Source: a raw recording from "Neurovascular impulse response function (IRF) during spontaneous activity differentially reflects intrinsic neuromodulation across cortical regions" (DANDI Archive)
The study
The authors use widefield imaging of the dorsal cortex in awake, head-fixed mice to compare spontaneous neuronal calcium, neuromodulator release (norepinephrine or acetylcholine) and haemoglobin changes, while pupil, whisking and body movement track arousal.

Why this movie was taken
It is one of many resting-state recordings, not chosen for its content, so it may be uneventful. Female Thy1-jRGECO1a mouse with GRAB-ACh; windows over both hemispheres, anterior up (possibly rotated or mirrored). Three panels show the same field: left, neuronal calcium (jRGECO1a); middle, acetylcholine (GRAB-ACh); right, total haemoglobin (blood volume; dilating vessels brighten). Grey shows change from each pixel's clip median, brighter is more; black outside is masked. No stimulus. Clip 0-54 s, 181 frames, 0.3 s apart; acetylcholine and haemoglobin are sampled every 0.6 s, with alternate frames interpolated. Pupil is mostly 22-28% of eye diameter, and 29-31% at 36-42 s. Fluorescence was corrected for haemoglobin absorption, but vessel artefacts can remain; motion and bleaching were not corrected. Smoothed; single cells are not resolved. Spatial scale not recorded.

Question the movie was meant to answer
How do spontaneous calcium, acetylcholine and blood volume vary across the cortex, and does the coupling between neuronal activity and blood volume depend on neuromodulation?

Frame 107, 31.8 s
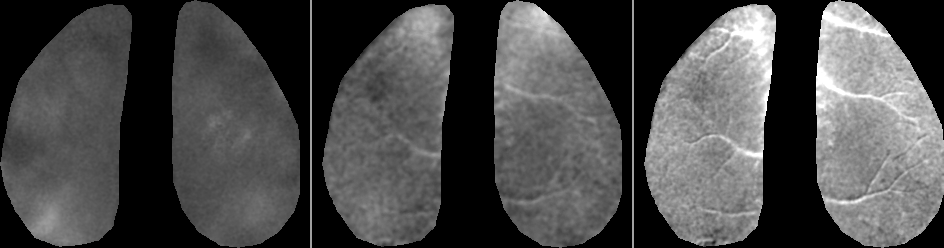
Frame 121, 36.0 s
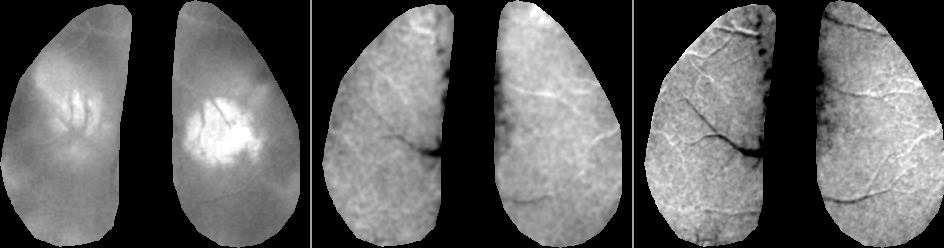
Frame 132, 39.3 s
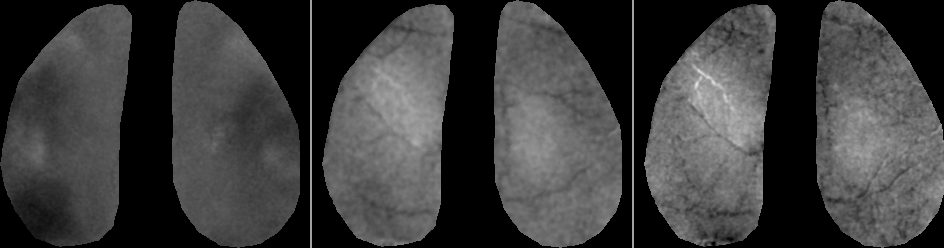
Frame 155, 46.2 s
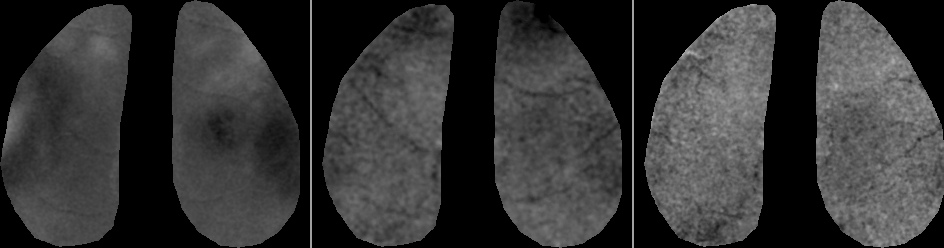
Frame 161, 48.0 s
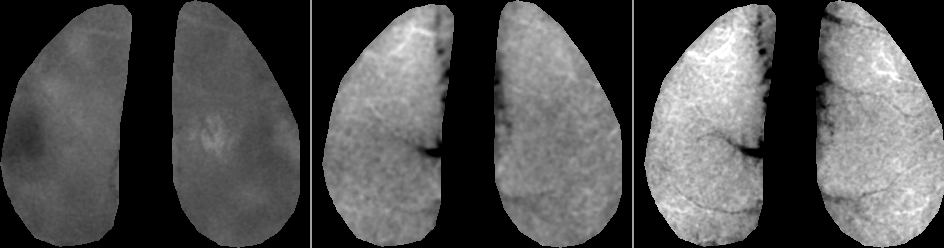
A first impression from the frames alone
Arteriolar filling seems to run from lateral branches toward limb cortex, and to start no later than the neuronal burst. Seen: at 35.4 s limb calcium is only starting, yet fine lateral branches are already bright in both hemispheres. By 36.9 s brightening covers branches reaching over limb cortex. By 38.4 s most lateral branches have turned dark while a short medial twig over limb cortex is still bright. Established: middle cerebral branches mostly supply this cortex from the lateral side, and conducted dilation from active tissue usually spreads upstream. Inference: this order is upstream to downstream, as if arousal or pressure opened feeding arterioles first and local activity then held the distal twig open after the feeders narrowed. That would make the clip's clearest 'neurovascular response' two overlapping processes.

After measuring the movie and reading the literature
Side arteries brighten early, but no filling wave
In one burst of limb-cortex activity, side branches on one half of the brain brightened before branches over the active patch, but this coincided with a rise in blood volume over the whole cortex, was not seen on the other half, and the side branches did not close first.

The idea was that lateral feeder arteries open before limb branches and before the neurons, and close first. The decisive tests (registration of raw frames, artery identity, many long bursts) could not be run. What could be measured is mostly against it.

In the one long burst, lateral segments rose first in 2 of 3 right branches and 0 of 2 left branches, and fell first in 0 of 5. The pooled right lead is 1.6 s, from one event. At 35.4 s, when the lateral vessels brighten, blood volume rose over the whole cortex, from -0.78 to +1.07 uM. The same vessels were equally bright in 5 of 76 outside frames, including 32.4 and 33.0 s. So the 35.4 s picture is largely a global swing.

That does not explain everything. Lateral contrast at 36.0-36.6 s was matched in none of 76 outside frames, its step at 35.4 s exceeded all 30 other global up-steps in two movies of this mouse, and lateral beat medial in only 12 of 20 and 6 of 10 of those. A small one-sided feeder rise, clearest in a branch mostly skirting the limb patch, remains possible; nearby veins darken at the same time.

Neither calcium nor the lateral vessels can be said to lead: both rise in the 35.4 s sample. The limb tissue itself behaves conventionally, peaking 1.2 s after calcium, and its branches stand out at 37.2 s on both sides. The dark lines at 38.4 s are vessels draining to the midline, not the traced arteries, which are still brighter than their flanks. An early drop in such veins during running is known (PMC11931294).

Another mouse, under noradrenergic blockade, offers one long medial burst. Its single laterally fed branch filled from tip to trunk; of three midline-fed branches one rose from the midline outward and two had no order. This speaks weakly against a general lateral-first rule and does not settle direction.

The processing matters. Haemoglobin is every sixth frame, unaveraged, so breathing or movement can alias; the 36.9 s frame is interpolated; median subtraction hides baseline vessels and shifts. Sub-sample order is therefore not secure in either direction, including the late lateral closing.

The nearest paper opened (PMC7481125) reports retrograde spread; PMC8270975 reports variable, overlapping onsets. Cause of the global swing, vessel type and flow direction are inferred. I conclude: ordinary local hyperaemia over a global swing, with a one-sided early feeder rise unproved.

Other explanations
(a) Upstream-to-downstream opening by arousal or pressure, about 12%. For: 2 of 3 right branches, 1.6 s pooled lead, excess beyond any outside frame at 36.0-36.6 s, R2 excess after component removal. Against: 0 of 2 left branches; 0 of 5 close lateral first; R2 lies mostly outside the patch (0, 0, 43 and 38% inside by quarter); the one laterally fed branch in another mouse fills tip first.
(b) Displacement or darkening of neighbouring veins, about 18%. For: paired-edge asymmetry 0.94 in R2 at 36.0 s; adjacent dark veins; vessel lines in calcium and acetylcholine panels at the same frames. Against: both flanks of R2 agree (worst-flank z 2.5-2.9 at 36.0 s), and component removal leaves R2. It could account for part of 36.0-36.6 s.
(c) Retrograde dilation from patch to feeders, about 10%. For: 2 of 2 left branches rise tip first by 0.6-0.9 s before pooling; 5 of 5 lateral segments fall last; 1 of 1 laterally fed branch in rec_16137834. Against: pooled left difference includes zero (-0.4 to +1.0 s), and the right side does not show it.

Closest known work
Nearest: PMC7481125 (opened, passages): awake mice, whisker response; total haemoglobin spreads from arteriole back to upstream pial artery at about 1.6 mm/s. Same: HbT timing along pial arteries. Differs: evoked, 0.25 s resolution, opposite direction to the claim.
PMC8270975 (opened, passages): onsets along cortical vascular arbours overlap and vary between networks. Same: no fixed order. Differs: two-photon, whisker stimulus.
PMC11931294 (opened, passages): locomotion gives an early HbT drop in large midline draining veins before the rise in whisker-region vessels. Same: dark midline-draining vessels as cortex fills. Differs: running, many averaged events.
PMC7758068 (opened, passages): whisking drives arteriole dilation and blood volume in awake mice. Differs: no branch order.
PMC7556878 (abstract only): locomotion drives arterial dilation.
Left as new: only an unproved one-sided early feeder rise in one spontaneous event.

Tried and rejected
Pixel-wise half-time maps: main movie rho -0.24 right (lateral earlier, for the claim) and +0.23 left; R2 was mostly below threshold. In rec_16137834 they gave medial-first rise (rho 0.31) and lateral-earlier fall (rho -0.28, for the reader's closing order). I first took this as the opposite of the claim, but branch tracing shows three of four branches enter at the midline, so medial-first is not downstream-first there; withdrawn. rec_16137743 and rec_16137755 maps gave medial-earlier rho 0.25, 0.38, 0.46 and -0.07 but mixed in veins and midline pixels; not used. Other limb bursts in the clip gave no distinct branch response. rec_16137760 bursts were lateral, with no limb-branch sequence in the frames viewed. rec_16137767 showed no vessel response in the frame examined. Registration was replaced by flank contrast and component removal.

